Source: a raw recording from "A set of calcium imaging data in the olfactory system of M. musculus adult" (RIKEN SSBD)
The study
Two-photon GCaMP imaging in living adult mice of sensory neurons, their axon terminals in olfactory bulb glomeruli, and mitral/tufted cells, comparing activity during nasal airflow and during odors at several dilutions.

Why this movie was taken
It is one trial of a concentration series that includes octylamine, 'Pna' (probably phenethylamine) and a blank. Here the odor is octylamine 1:2700 (name and dilution inferred from the file label). The mouse is tracheotomized, with artificial sniffing, one cycle per 0.6 s (inferred). GCaMP3 reports calcium in mitral/tufted cells, inferred to be dendrites in glomeruli. Both panels show the same 509 x 24 µm strip, 0.66 µm per pixel. Top, gray: fluorescence, fixed contrast, lightly smoothed. Bottom: dF/F against the mean of 48-53 s, 4 µm blur: black no change, red +30%, yellow +80%, white +150% or more, blue -25%, cyan -50%. 207 frames, 0.106 s apart, each the mean of 3 scans, cover 48.0-69.8 s of a 73 s recording. Stimulus times are not recorded; odor onset at about 55 s is only an inference from sampled trials of the series, and odor end is unknown. No motion or bleaching correction; detector offset not subtracted. No structures are labelled.

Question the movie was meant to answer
Does mitral/tufted cell calcium change during this odor trial, and if so where, when, in which direction and with what relation to the sniff cycle?

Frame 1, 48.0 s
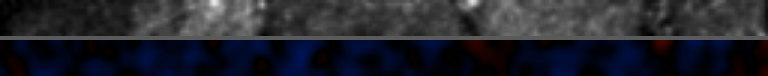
Mitral and tufted cells, the output neurons of the olfactory bulb, are at or slightly below their pre-odor calcium level here. Each typically sends its apical dendrite into one glomerulus, where axons of sensory neurons expressing the same odorant receptor release glutamate onto it. Local interneurons inhibit both the sensory terminals and the output cells, so an odor can raise or lower mitral/tufted activity. Airflow matters too: in other work, sensory neurons respond to the mechanical force of nasal airflow, and sniffing alone can pace the bulb.

GCaMP3 follows calcium entering with spikes and synaptic drive, but its slow decay blurs activity across 0.6 s sniffs. The trial asks what octylamine adds to, or removes from, that airflow-driven state.

The labelled dendrites form several broad, finely textured territories separated by narrow dark gaps, probably neighbouring glomerular tufts with unlabelled cells or vessels between them. A few compact bright spots may be cell bodies or thick dendrites. Resting brightness differs between territories, which may reflect GCaMP3 expression as much as activity. Most of the tissue sits weakly below its 48–53 s mean, with a few small patches slightly above it. This could be a low point of the sniff cycle or noise; one frame cannot separate them.

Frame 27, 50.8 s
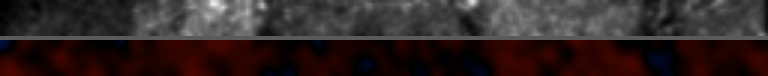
Before the inferred odor onset, mitral/tufted dendrites already follow the artificial sniff. Calcium in the brightest territory and its dimmer neighbour peaks about 6–10% above its mean at 48.3, 49.0, 49.6, 50.1 and 50.8 s and falls to about 5% below it in between, a 0.60 s cycle. In other work, nasal airflow itself paces the bulb, mainly through the mechanical sensitivity of olfactory sensory neurons (PMC8007577). The no-odor trial of this series shows the same cycle, so airflow, rather than odor, probably drives it.

The other territories share the rhythm at different strengths. The large territory beyond the next gap swings somewhat less and lags by about 0.05 s, which is why it can still be high at 50.3 s when the brightest one has already fallen. The tissue between swings only about 2–3% to either side, and so do both end tufts. Dendrites in one glomerulus share sensory input and are coupled, so each tuft moves as a unit with its own airflow sensitivity. The dendritic texture barely moves sideways, so gross movement does not explain the cycle; slight focus shifts in step with it cannot be excluded.

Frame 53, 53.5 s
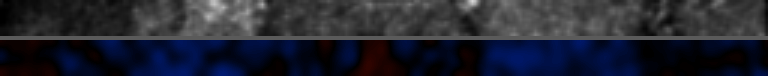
Mitral/tufted dendrites keep cycling with the sniff, with no sustained response before the inferred odor onset. The brightest territory and its dimmer neighbour peak at 51.3, 51.9, 52.6 and 53.1 s, about 4–9% above the mean, and drop to about 8–10% below it in the troughs between. Each rise takes about 0.2 s and each fall about 0.3–0.4 s, as expected if a puff briefly releases glutamate and GCaMP3 then decays. The swing hardly changes from cycle to cycle, so this is a steady airflow-paced state rather than slow spontaneous activity.

The large territory beyond the far gap keeps the same period, but its level drifts: its peaks sink from about 5–7% above the mean at 51.4 s to about zero at 53.1 s, and by 53.5 s it lies about 7% below it. A slow change in its excitability or local inhibition could do this, and the no-odor trial shows slow drifts of at least this size in the same territory. The end tufts and the tissue between fluctuate by only a few percent.

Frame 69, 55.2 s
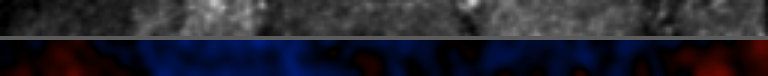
Mitral/tufted dendrites are still following the artificial sniff. Calcium in the brightest territory and its dimmer neighbour bottoms at 53.5, 54.0, 54.7 and 55.2 s and returns to just above baseline at 53.7, 54.3 and 54.9 s, the same 0.6 s cycle as before. The two always move together and span about 90 µm, so they probably belong to one glomerulus whose dendrites differ in GCaMP3 level or depth.

The brightest territory falls about 10–12% below its mean at 54.0 and 54.7 s, slightly deeper than earlier, and the large territory beyond the far gap dips nearly as far, about 8%. Each puff probably drives airflow-sensitive sensory axons, with inhibition and calcium clearance lowering the signal between puffs. Slight focus shifts could add to dips this widespread and fast.

At 55.2 s, both end tufts are about 3–5% above their mean, with patches near 10%, while every other territory is at its trough. That is within their earlier range but at the wrong point in the cycle, so it could be the start of an odor effect; one sample near the inferred onset cannot tell.

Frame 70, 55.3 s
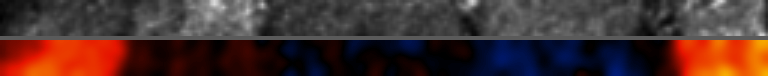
Mitral/tufted dendrites in two glomerular territories, at opposite ends of the strip, have begun a strong excitatory response, probably to octylamine. Within one frame, about 0.1 s, their calcium climbs from about 3–5% above baseline to about 36% and 44%. Neither tuft makes such a jump in the no-odor trial, and the dendritic texture brightens in place, which argues against movement. The faint rise there at 55.2 s, which I left open, was therefore most likely the start of this response.

Both responses stop sharply at their inner borders, with some 350 µm of tissue between them that does not join in. This fits two receptor types binding the odor, with each one's axons releasing glutamate onto its own tuft; in the phenethylamine trials only one of the two tufts is excited. Their near-simultaneous start points to a shared trigger, probably one odor-laden sniff.

Between them, the brightest territory recovers from its trough to about 4% above baseline, as its sniff rhythm predicts, while the large territory stays about 6% low. Neither shows clear odor excitation or inhibition yet.

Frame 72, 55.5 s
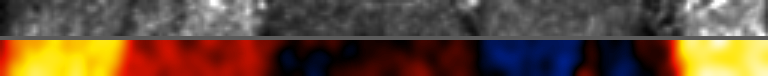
Calcium keeps building in the mitral/tufted dendrites of the two end territories, probably because octylamine-driven sensory axons are still releasing glutamate onto them. In 0.2 s, one tuft goes from about 36% to 80% above baseline. The other reaches about 80% in the first 0.1 s, then about 103%, climbing a little more slowly, perhaps as its drive levels off. Their inner borders hold, so excitation stays within each glomerulus.

The brightest territory and its dimmer neighbour now rise too, from near baseline to about 20–23% above it, and stop at the dark gap. The rise is even across both, unlike light scattered from the strong responder. It is already about twice their earlier sniff peaks, so a weaker odor response, starting about 0.1 s after that of the end tufts, is probably adding to the airflow rhythm; another cycle should tell.

The large territory beyond the far gap slides to about 7% below baseline just when its own sniff peak was due. A weaker airflow-driven input or inhibition through interneurons could cancel that peak. The dip itself is no deeper than earlier troughs, so it is the missing rise that is new.

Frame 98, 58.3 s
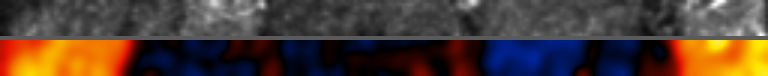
Mitral/tufted dendrites now separate into three kinds of odor response. The two end tufts peak at 55.9–56.0 s, at about 113% and 134% above baseline, then weaken sniff by sniff. Successive peaks about 0.6 s apart reach roughly 98, 79, 74 and 61% in one and 104, 82, 72 and 68% in the other, with clear troughs between. Each puff probably still delivers octylamine, but sensory adaptation or local inhibition trims what it evokes.

The brightest territory and its dimmer neighbour reach about 43–49% at 55.8–56.4 s, well beyond their sniff peaks, so they do have a weaker odor response. It is transient: peaks fall to about 30–34% at 57.0 s and 14% at 57.6 s, and calcium is slightly below baseline by 58.1 s. Weaker receptor input that adapts, or inhibition recruited later, could explain this.

The large territory beyond the far gap sinks slowly from about 5% to 10% below baseline, and its sniff swings shrink from about 8% to 2–3%. The odor therefore removes its airflow-paced activity. Other work found suppressed mitral/tufted calcium nearly always accompanied by reduced glutamate input (PMC8059884), so less sensory drive is at least as likely as lateral inhibition. The tissue between keeps its small rhythm, arguing against general bleaching or a focus shift.

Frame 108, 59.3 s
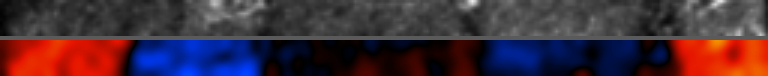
The brightest territory and its dimmer neighbour have switched from excitation to suppression. Their mitral/tufted calcium slides from about 3% below baseline at 58.3 s to about 16% below it at 59.3 s. Before odor, each sniff moved calcium here by about 15%; now the rebound at 58.9 s is only about 2–4%, so the airflow rhythm has nearly vanished as the level falls. A silenced airflow input, through adaptation of the sensory neurons or odor acting against their drive, explains both. Inhibition that outlasts a weak input could also do it.

The end tufts stay excited and keep the sniff rhythm they have shown since their first peak: both fall to about 38–40% by 58.8 s, rebound to about 55% and 66% at 59.0 s and fall again to about 30–35% at 59.3 s. Each puff probably still delivers octylamine, and the slow loss of peak height and trough depth continues the earlier adaptation.

The large territory beyond the far gap stays about 8–9% low with almost no sniff swing, while the tissue between keeps its small rhythm about 1–6% above baseline, so the suppression remains territory-specific.

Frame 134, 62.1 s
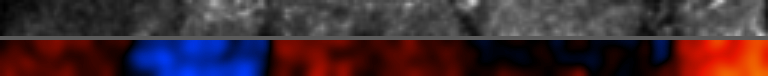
Odor drive to the two end tufts is probably ending. Until 61.5 s both answer every puff, with steady peaks near 50% and 65% above baseline and a last, larger peak of about 79% in the stronger one. The peak due at about 62.1 s then fails to appear: calcium keeps draining, to about 9% in the weaker tuft and 34% in the stronger by 62.1 s. The airflow itself has not stopped, because the tissue between rises on time. In the other odor trials of this series, responses also start to break down at about 61–62 s, so the odor was probably switched off then.

The brightest territory and its dimmer neighbour sink to about 16–23% below baseline and stay there over several cycles, with sniff swings of only about 2–7%. Silenced airflow input, longer-lasting inhibition, or both, would fit.

The large territory beyond the far gap begins to ease back from about 60.6 s, while the end tufts are still driven, and reaches baseline by 62.1 s. Its suppression therefore fades before the odor response ends. The tissue between rises to about 10% at 62.1 s. The no-odor trial shows a similar step at this time, so a change in airflow is a likelier cause than release from inhibition.

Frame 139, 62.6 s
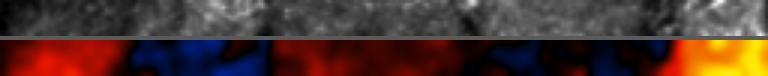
Puff-timed excitation returns across the bulb after one missing beat. Calcium in both end tufts, without a sniff peak since 61.5 s, bottoms at 62.4 s, near baseline in the weaker and 14% in the stronger, then climbs within 0.2 s to about 23% and 65%. The slow fall and fast rise fit calcium clearance and GCaMP3 decay interrupted by renewed glutamate release. If the odor has been switched off, this puff could carry residual octylamine: in other work, small responses just after an odor were put down to incomplete clearance from the nose (PMC6597857). Airflow alone moved these tufts by only a few percent before odor, so it is unlikely to be the whole drive.

The brightest territory and its dimmer neighbour rise with them, from about 19% below baseline to 4–6% below. This swing of about 15% is their first full-sized sniff response since the odor response faded, so their airflow input has come back even though their level is still low.

The tissue between falls to about 3% by 62.4 s and rises to about 9% again, so its step up at 62.1 s lasts into a second cycle. The large territory stays near baseline.

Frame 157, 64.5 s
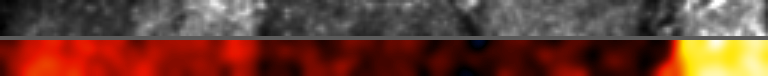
Suppression is lifting in the brightest territory and its dimmer neighbour. Over successive sniffs, 0.6 s apart, their mitral/tufted calcium peaks at about 8%, 15% and 21% above baseline at 63.3, 63.9 and 64.5 s, while the troughs rise from about 14% below it to just above baseline. The swing stays near 17–19%, about as large as before odor, so each puff evokes much the same response on a rising level. Sensory axons recovering their ongoing drive, or fading inhibition, could lift that level. The same territory dips and then overshoots after phenethylamine 1:2700, so octylamine need not linger for this.

The stronger end tuft regrows, its peaks climbing from about 66% to 103% and its troughs from about 41% to 62%, whereas the weaker one cycles between about 10–17% and 24–33% without lasting growth. Lateral inhibition from the stronger tuft is an unlikely cause of the suppression, which fades as that tuft strengthens. Residual octylamine could sustain the stronger tuft, but a post-odor rebound is also possible.

The large territory moves from baseline to about 10% above it, crossing into excitation at about 63.5 s, which does not happen in the no-odor trial.

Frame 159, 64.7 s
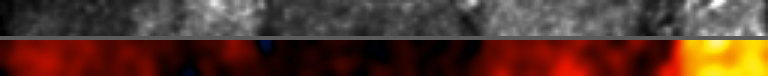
Calcium in most of the mitral/tufted dendrites falls after the last sniff peak, while the large territory beyond the far gap rises. In about 0.2 s, the brightest territory and its dimmer neighbour drop from about 20% above baseline to 0-5%, the weaker end tuft from about 30% to 15-20%, and the stronger one from 90-100% to 70-80%. The tissue between slips back to baseline too. Glutamate release has probably paused between puffs, leaving clearance and GCaMP3 decay to lower the signal.

The large territory instead climbs steadily from about 5-10% to 12-18%, and the rise stops at its gap. Light scattered from the stronger tuft cannot explain this, because that tuft is dimming, and opposite changes argue against a shared focus shift. Its dendrites are now excited rather than merely unsuppressed, perhaps because they fire later in the sniff or are released from inhibition as neighbours quieten. One cycle cannot separate these.

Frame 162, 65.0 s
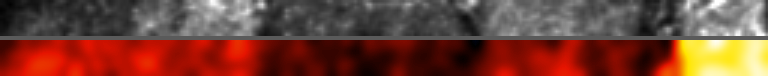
A new puff has probably reached the nose. Mitral/tufted calcium bottoms out at 64.8 s, then climbs quickly in four of the five territories. By 65.0 s the brightest territory and its dimmer neighbour go from about 7% to about 25% above baseline, the weaker end tuft from about 12% to 28%, and the stronger one from about 67% to 106%. The tissue between rises only from about 2% to 8%, and the step at its border with the brightest territory is sharp, so the drive still differs by glomerulus.

The brightest territory slightly exceeds its 64.5 s peak, and even its trough was above baseline, so its recovery from suppression has become net excitation. The size of its puff response, about 18%, is unchanged; it is the level beneath that has risen. Fading inhibition or a raised ongoing input would do this better than stronger puffs.

The large territory does not join the rise. It holds at about 16–19%, slightly lower at 64.9 s. This supports a later sniff phase only weakly; a slow, sustained excitation fits as well.

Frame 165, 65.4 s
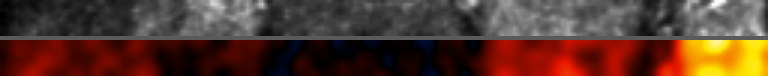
Mitral/tufted dendrites in most territories are in the falling phase of another sniff, probably because glutamate release has stopped while calcium clearance and GCaMP3 decay continue. By 65.4 s the weaker end tuft drops from about 28% to 13% above baseline, and the stronger one from about 106% to 71%. The brightest territory and its dimmer neighbour fall from about 25% to 6–7%, so a border with the weaker tuft reappears. The tissue between slips to just above zero.

These lows, one sniff after those at 64.8 s, are similar in depth. The brightest territory's excitation is therefore large at sniff peaks and slight between them, and its level between puffs has stopped rising.

The large territory again goes the other way, edging from about 19% to 21%. Its second rise during a shared fall strengthens the case for a later sniff phase, although a slow ramp remains possible because it shows no clear trough.

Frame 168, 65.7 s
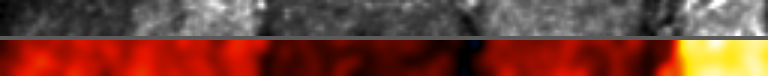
Another puff probably drives most of these glomeruli, and the large territory moves against them again. Mitral/tufted calcium turns upward at 65.5 s, first in the brightest territory and its dimmer neighbour, which climb from about 6% to about 25% above baseline by 65.7 s. The weaker end tuft goes from about 13% to 26%, and the stronger one from about 71% to 105%, mostly after 65.5 s. These levels resemble those at 65.0 s, about one sniff earlier, so the recovering glomeruli may have reached a new steady level, unless calcium is still rising.

The large territory meanwhile eases from about 21% to 18% over successive frames. Having risen during two shared falls, it now falls during a shared rise, which favours sniff-locked activity in opposite phase. Such a rhythm could still ride on a slow ramp, because its lows as well as its highs lie above those of the cycles before. Its receptor input may arrive later, or interneurons driven by each puff may briefly inhibit it; calcium alone cannot distinguish these.

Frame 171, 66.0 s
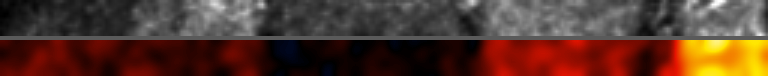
Most glomeruli are between puffs again: glutamate release has probably stopped, leaving clearance and GCaMP3 decay to lower mitral/tufted calcium. None of these territories exceeds its 65.7 s level, so that was the sniff peak, and its match to 65.0 s means they have probably reached a steady post-recovery level. The brightest territory and its dimmer neighbour fall from about 25% to 8% above baseline, the weaker end tuft from about 26% to 10%, and the stronger one from about 105% to 69%, with most of the loss after 65.8 s. The tissue between slips to about 2%.

The large territory again rises, from about 18% to 20–21%, mostly by 65.8 s, before its neighbours have fallen far. Delayed input therefore fits at least as well as release from inhibition by quieter neighbours. This third rise during a shared fall supports sniff-locked opposite phase. Before odor its rhythm ran almost in step with the brightest territory's, only about 0.05 s behind, so octylamine may have changed its timing.

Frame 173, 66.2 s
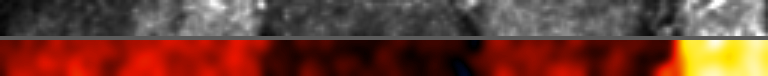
Another puff has probably reached the nose, and mitral/tufted dendrites in four territories take up calcium again. The weaker end tuft, the brightest territory and the dimmer neighbour start to rise by 66.1 s and go from about 8–10% to 23–26% above baseline by 66.2 s, fast enough to suggest renewed glutamate release, and the border between them fades. The stronger end tuft climbs from about 69% to 101%, and the tissue between from about 2% to 5%. These levels nearly match those at 65.7 s, about one sniff earlier, supporting a steady level in these glomeruli.

The large territory again falls, from about 20% to 16%. Its highs at 65.4 and 66.0 s are one sniff apart, so it follows the airflow cycle in opposite phase. Its decline is already visible at 66.1 s, as the others only begin to rise, which fits the end of a late-phase input at least as well as inhibition by the new puff.

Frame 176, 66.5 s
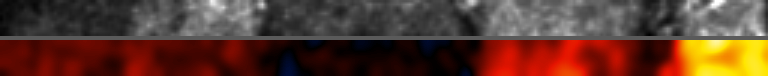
Mitral/tufted dendrites in the large territory take up calcium again in their late sniff phase, more strongly than before. They climb steadily from about 16% above baseline to about 24% by 66.5 s, exceeding the 20–21% highs of the last two cycles. Their rise is under way at 66.3 s, while the brightest territory, its dimmer neighbour and both end tufts are still near their peaks. Delayed excitatory input therefore fits better than release from inhibition by quieter neighbours, although fading interneuron activity could still contribute.

The other glomeruli are entering the gap between puffs, probably as glutamate release stops and calcium clears. The weaker end tuft, the brightest territory and its neighbour fall from about 23–26% to 10–12%, mostly after 66.3 s, and the stronger tuft from about 105% to 75%. The tissue between slips to about 2%.

The steady level I described therefore applies only to the early-phase glomeruli; the large territory may still be climbing, but one larger peak cannot establish a trend.

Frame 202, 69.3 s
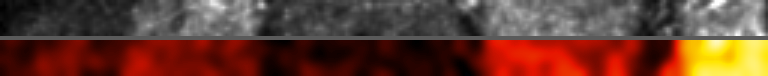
Mitral/tufted dendrites in the large territory become steadily more excited while keeping a small sniff rhythm in opposite phase. Their calcium is about 23–25% above baseline when the other glomeruli peak at 66.9 and 67.5 s, against about 16% at the 66.2 s peak, then stays near 28–33% from 67.8 s onward. Swings of about 5% continue, with highs at about 67.2, 67.8 and 69.1 s, between the neighbours' peaks. Slow excitation therefore underlies the rhythm. Accumulating late-phase input, waning inhibition or incomplete calcium clearance between sniffs could each cause it.

Puffs still drive the others every 0.6 s, but their levels are sinking. From 66.9 to 69.3 s, successive peaks in the brightest territory fall from about 24% to 14% above baseline, and in the weaker end tuft from about 22% to 12%. The brightest territory's swing stays near 15–17%, so mainly its level declines, whereas the weaker tuft's swing also shrinks, from about 13% to 10%. The stronger tuft eases from about 104% to 89% at its peaks with its swing unchanged. Fading residual odor could explain the end tufts, and returning inhibition the brightest territory. The tissue between stays near baseline, arguing against a global drift.

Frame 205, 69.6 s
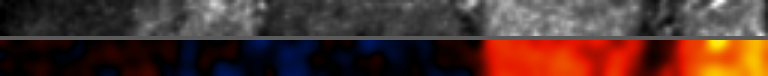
Most of the mitral/tufted dendrites are between puffs again, probably losing calcium as glutamate release stops. From 69.3 to 69.6 s, the weaker end tuft, the brightest territory and its dimmer neighbour fall from about 12–18% above baseline to roughly zero. The stronger tuft barely changes until 69.4 s, then drops from about 85% to 54%. The tissue between slips to about 1% below baseline.

The slow start to this fall places 69.3 s near a sniff peak. This trough is the lowest in a run that has deepened over several cycles, from about 6% in the brightest territory at 66.7 s, so the slow decline of the early-phase glomeruli continues. Fading residual odor or renewed inhibition could explain it.

The large territory again does not follow, edging up to about 33%. Its sustained excitation therefore continues, with its small opposite-phase rhythm, and a shared focus shift cannot account for it.

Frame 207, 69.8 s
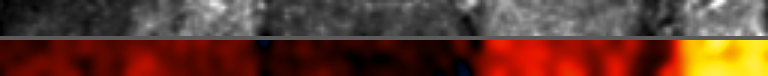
Another puff has probably reached the nose, so sniff-driven input to these mitral/tufted dendrites persists as the movie ends. From 69.6 to 69.8 s, calcium in the weaker end tuft, the brightest territory and its dimmer neighbour climbs from roughly baseline to about 11–16% above it. The stronger tuft gains more, from about 54% to 81%, and the tissue between returns to about 4%. The rise comes about 0.5 s after the high at 69.3 s and speeds up in the last 0.1 s in all but the stronger tuft. It may therefore not have peaked, so this last beat neither extends nor ends the slow decline of the preceding sniffs.

The large territory again goes the other way, easing from about 33% to 25%. Its opposite-phase rhythm therefore survives on top of sustained excitation. Late-phase input ending, or brief inhibition triggered by the puff, could cause the dip. These opposite changes argue against a shared focus shift and show that the glomeruli still differ in the timing, as well as the strength, of their responses.

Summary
Mitral/tufted dendrites in each glomerulus combine sensory-axon glutamate with local inhibition, and GCaMP3 reports the resulting calcium. From the first frames every territory follows the 0.60 s sniff, most strongly the brightest territory and its dimmer neighbour (probably one glomerulus), by about 15% per cycle. At 55.3 s both end tufts rise abruptly, peaking at 56.0 s at about 113% and 134%, then decline sniff by sniff. The brightest territory reaches 43–49%, falls to about 20% below baseline by 60–62 s and nearly loses its sniff swing. The large territory sits about 5–12% low, also without its swing, until about 61 s. At about 62 s the end tufts miss a beat, probably because odor ends. Then the brightest territory's full swing returns on a rising level, the stronger end tuft regrows to about 105%, the weaker cycles below about 33%, and the large territory climbs to about 33% in nearly opposite phase. After about 67 s all but the large one slowly decline.

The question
Yes, calcium changes, by territory: both end tufts rise from 55.3 s, the brightest territory rises, falls and recovers, and the large one falls slightly and later rises. Sniff modulation is present throughout, before odor and in the no-odor trial, so airflow drives it; odor enlarges it in the end tufts and nearly abolishes it in the brightest and large territories. In the no-odor trial the end tufts stay within about 15%, supporting octylamine as the cause. That trial also shows slow shifts and small steps near 55 and 62 s, reaching about 11% below baseline in the brightest territory and 25% above it in the large one, so the large territory's shallow dip is attributed less securely, mainly from its lost swing. Tissue between stays within about 11% of baseline, arguing against bleaching or a shared focus shift. Stimulus times, true sniff phase and spiking remain unknown; the odor end is inferred, and the unsubtracted offset limits amplitude comparisons.

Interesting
1. The large territory turns from suppression to excitation, lagging its neighbours by about 0.25 s where it lagged 0.05 s before odor. At octylamine 1:300 the excitation starts earlier, near 60 s, and reaches about 80%, so it is probably a slow, dose-dependent odor response rather than release at odor end. Imaging its sensory terminals with recorded airflow, then blocking GABA receptors locally, would separate late input from inhibition.

2. In the brightest territory, suppression and loss of the airflow rhythm come together, and the rhythm returns within one or two sniffs of the probable odor end, before the level recovers. Lost sensory drive fits at least as well as lateral inhibition; other work found reduced glutamate input behind nearly all suppressed mitral/tufted calcium (PMC8059884). I am confident of the sequence, not the mechanism. Simultaneous terminal and mitral/tufted imaging would test it.

3. The end tufts start together, but only the stronger regrows after the probable odor end. It also persists after octylamine 1:300, yet returns to baseline after phenethylamine, which excites it more. Lingering octylamine at a high-affinity receptor, or an odor-specific after-effect, could sustain it. Measuring odor at the nose would test this.

